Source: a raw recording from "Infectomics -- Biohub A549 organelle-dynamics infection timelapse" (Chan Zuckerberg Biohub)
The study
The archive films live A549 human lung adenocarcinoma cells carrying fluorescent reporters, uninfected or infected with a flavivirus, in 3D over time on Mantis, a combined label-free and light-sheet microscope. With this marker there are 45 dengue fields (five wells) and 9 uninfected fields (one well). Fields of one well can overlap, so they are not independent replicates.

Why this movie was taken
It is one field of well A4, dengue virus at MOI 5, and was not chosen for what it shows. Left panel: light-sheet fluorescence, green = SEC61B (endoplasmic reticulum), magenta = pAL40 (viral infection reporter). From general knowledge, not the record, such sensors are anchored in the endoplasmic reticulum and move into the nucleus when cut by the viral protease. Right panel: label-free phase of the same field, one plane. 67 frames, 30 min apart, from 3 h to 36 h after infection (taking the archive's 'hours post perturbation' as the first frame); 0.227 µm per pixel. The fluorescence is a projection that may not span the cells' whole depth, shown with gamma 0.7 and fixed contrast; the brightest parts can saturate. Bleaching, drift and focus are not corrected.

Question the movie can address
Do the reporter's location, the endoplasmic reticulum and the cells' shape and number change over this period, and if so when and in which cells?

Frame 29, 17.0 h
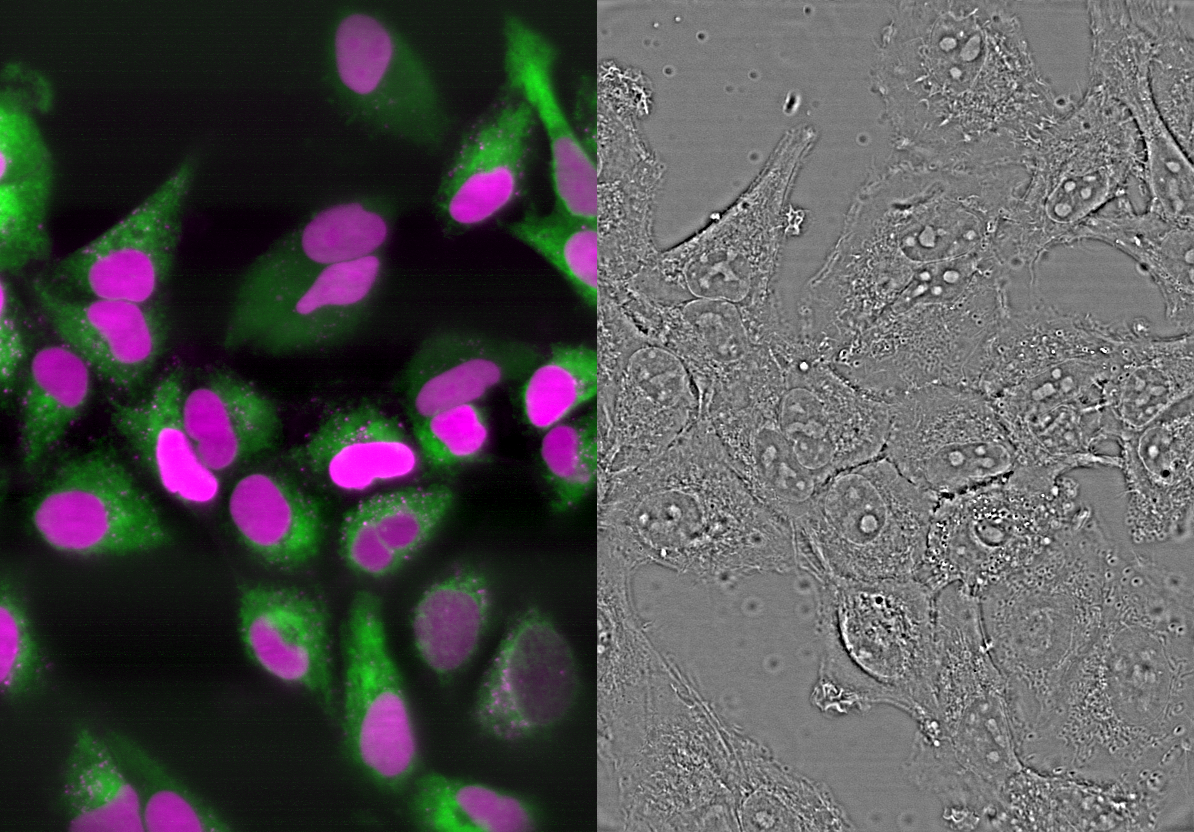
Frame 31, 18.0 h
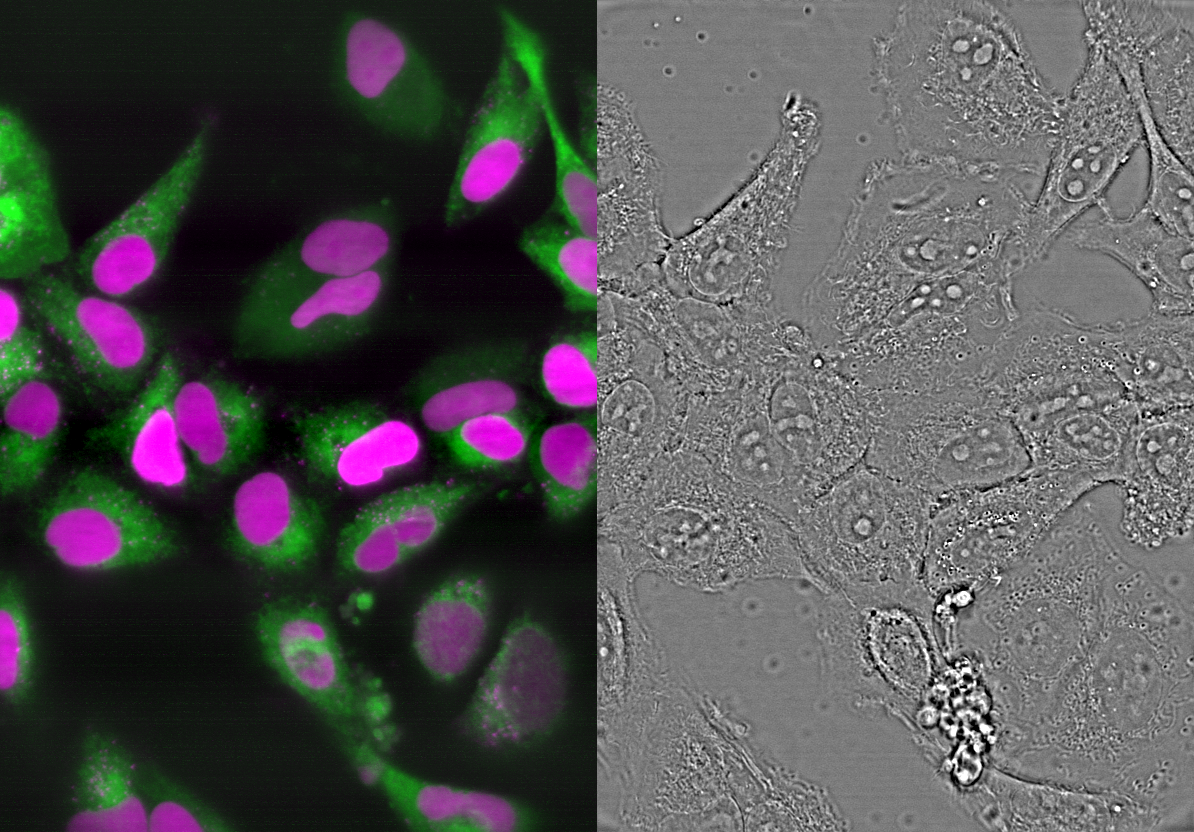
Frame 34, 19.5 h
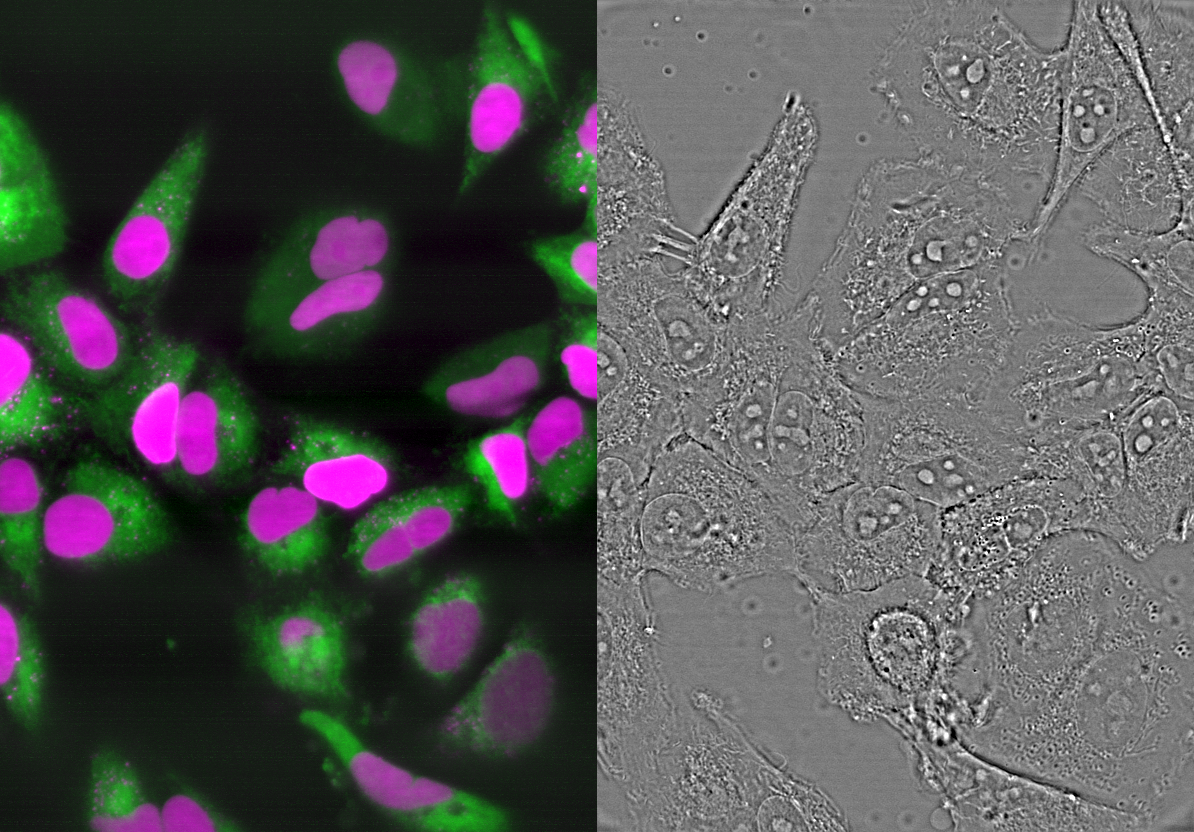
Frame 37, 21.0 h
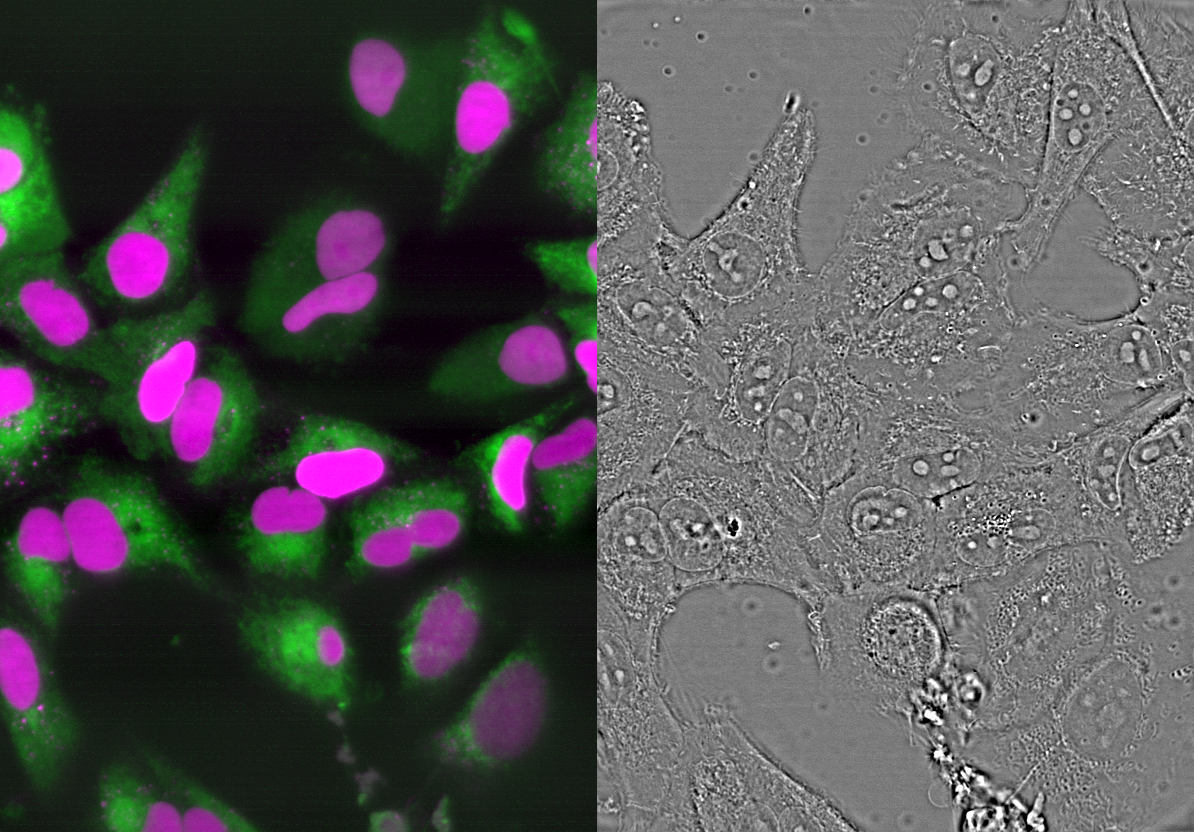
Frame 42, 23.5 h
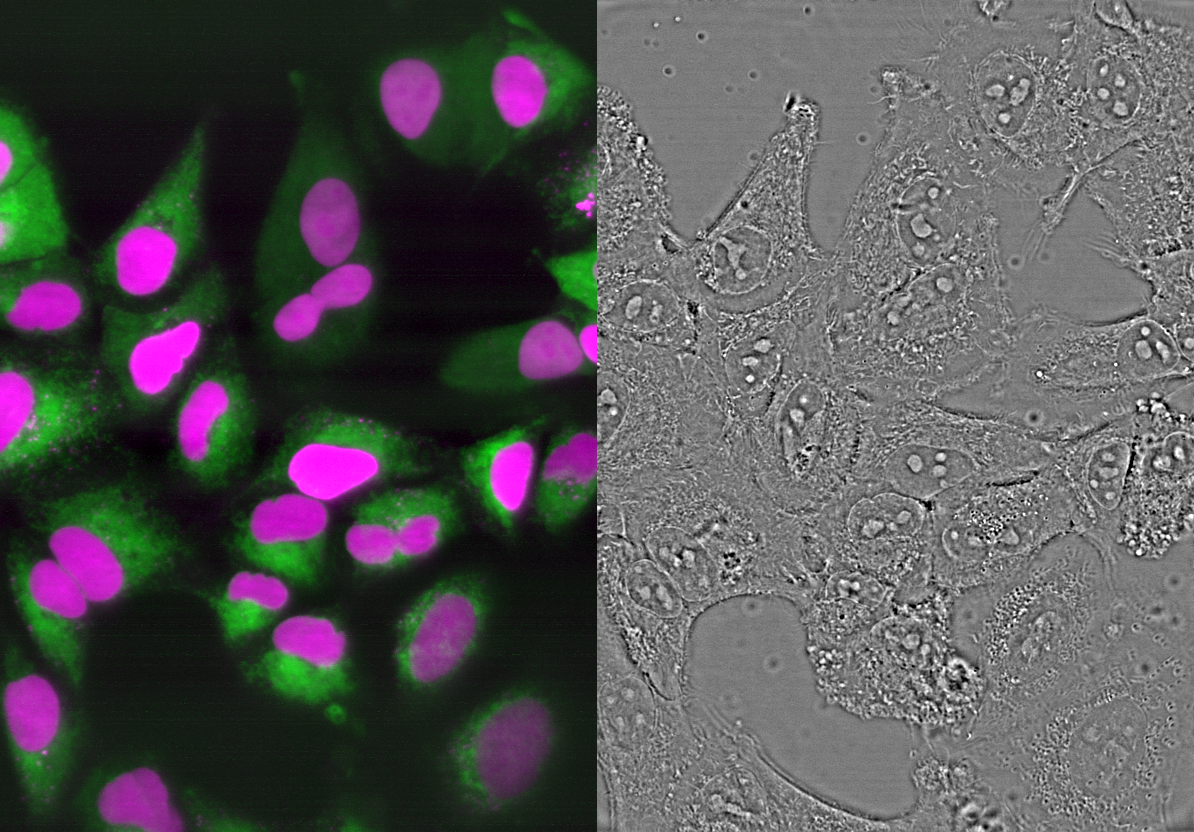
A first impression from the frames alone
A dense SEC61B zone that dents the nucleus is present before mitosis and again in both daughters. Seen: the mother's nucleus bends around a SEC61B-rich zone from 17 h. After division at 22 h the lower daughter's nucleus bends, and the upper daughter, hardly discussed in the notes, holds its nucleus as a cap against bright SEC61B for most of 24.5 to 36 h. Known: flaviviruses rearrange perinuclear ER, and a centrosome with its crowded organelles can also dent a nucleus. Inference: the membrane mass, or the condition producing it, may be passed to both daughters. That would be a way for an infected cell to hand on a replication compartment.

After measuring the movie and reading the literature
Dense ER beside bent nuclei before, after division
In one dengue-infected lung cell and its two daughters the endoplasmic reticulum is packed against the nucleus, but equally deep nuclear dents occur in uninfected cells (13 of 47, against 28 of 99 in dengue fields) and this one pair cannot show that a viral compartment was handed down.

Whether a viral compartment was inherited could not be tested: no viral antigen, organelle marker or full-depth stack is available, and there is one lineage.

What is seen: by 16.5-17.5 h the square cell has SEC61B about 2.2-2.35 times the surrounding level beside its nucleus, which bends around it. It divides at 21.5-22 h. Both daughters soon have dense ER against the nucleus. The lower one's nucleus is hardly dented at first, then indented by 3.6-7.8 px (up to 1.8 um) from 27 h; the upper one's is mainly a flattened cap.

The bend does not begin at 17 h. It is there at 3 h, before the protease signal and while the ER ratio is only about 1.5, deepens at 13.5-14.5 h and is gone at 16 h. Dents of 5 px or more occur in 13 of 47 uninfected nuclei, against 9 of 41 dengue nuclei by the same method and 28 of 99 by reporter masks. One of two uninfected divisions gave two daughters with dense ER and dents; the other did not. Of three other dengue divisions one was concordant. Denting is thus ordinary here; a centrosome/Golgi cause is inferred.

ER crowding differs more. Ratios above 1.9 were found in 27 of 41 (or 48 of 99 by reporter masks) late dengue nuclei and 9 of 47 uninfected ones; the difference survives changes of ring, cut-off and saturation, and it grows with time only in dengue fields. Against this, it is weak in this very field (8 of 26), nuclei are not independent, and all controls are one well. Concentration of ER in a perinuclear replication compartment is known for Zika and, by the paper's text, dengue (PMC10754076), and a similar reporter rises with perinuclear ER (PMC9640912).

In mitosis the ER is a shell round the chromosomes and no patch can be followed; the compaction measure did not settle it. With 8 of 26 to 27 of 41 nuclei positive, two positive daughters would arise by chance in roughly 10-44% of pairs, so this one pair is weak evidence either way. The projection could have made part of the mother's nuclear shape at 17.5-21 h, when most of her nucleus leaves it, and thickness could add to the ER ratio.

Verdict: real pictures, onset misdated, denting ordinary, ER crowding already known, inheritance possible but unsupported.

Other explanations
A. Replication compartment inherited by both daughters: for, dense ER in mother and both daughters soon after division, and only 8/26 nuclei of this field are as dense, so a pair is not trivially common; against, no patch trackable in mitosis, no viral marker, daughters barely dented at first, 1 of 2 uninfected divisions looks alike. About 6%.
B. Centrosome/Golgi crowding with no viral part: for, bend at 3 h, 13/47 uninfected dented, and 9/47 uninfected also have dense ER; against, ER ratio rises only in the dengue fields. About 10%.
C. Projection/depth effect: can make the mother's shapes at 17.5-21 h and could inflate ER ratio where the cell is thick beside the nucleus (rounder infected cells); full-depth stacks are not available. It does not readily explain hours of cap-and-dense-ER in flat daughters. About 4% as the whole story.
D. Sisters pressing on each other: plausible contributor (nuclei abut), not testable here.

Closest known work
Nearest, PMC10754076 (opened): live ZIKV in HeLa; ER concentrates into perinuclear main replication compartments with NS proteins and dsRNA, >80% of infected cells at 32 h; DENV said to do the same (Fig. S2B-E by text, not viewed). Same: dense juxtanuclear ER, rising from 16 h. Differs: no host-cell division or nuclear denting in the text read. Left as new: only following one such cell through mitosis, which proves nothing about inheritance.
PMC9640912 (opened, passages): DENV protease reporter plus ER marker in live U2OS; perinuclear ER rises with nuclear reporter, not in mock.
PMC8699624 (opened, passages): ZIKV viroplasm with centrosome/Golgi; DENV-2 viroplasms shown; the few mitotic infected cells had normal spindles and cytokinesis.
PMC13288479 (opened by search terms, one passage; abstract): asymmetric juxtanuclear clustering of WNV/ZIKV vesicles in A549.
PMC13517270 (opened by search terms, no match).
Abstracts only: PMC7708840 (dense central ER in ZIKV), PMC13337110 (ER gathers at centrosomes in mitosis, symmetric inheritance), PMC3447744 (kidney-shaped nucleus round the HCMV compartment).

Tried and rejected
Dent as an infection sign: not supported (13/47 v 28/99 or 9/41). Solidity: direction depends on the mask. Patch tracking by compaction index: uninformative. Automatic SEC61B-hole segmentation: many holes were intercellular gaps, so uninfected seeds and 4 h exclusions were chosen by eye; 47/64 uninfected and 41/99 dengue seeds grew, and the lost dengue seeds included the two daughters, so a check repeated the comparison with all reporter masks. On the same 41 nuclei reporter masks give lower ER ratios than hole masks (1.88 v 2.06), so the mixed comparison is conservative for ER but not fair for solidity. Early mother masks cover only part of the nucleus; only the 3.0-3.5 h bend, visible by eye, is used. Some lineage masks in a check are partial or merged, so lineages are judged by eye as well.

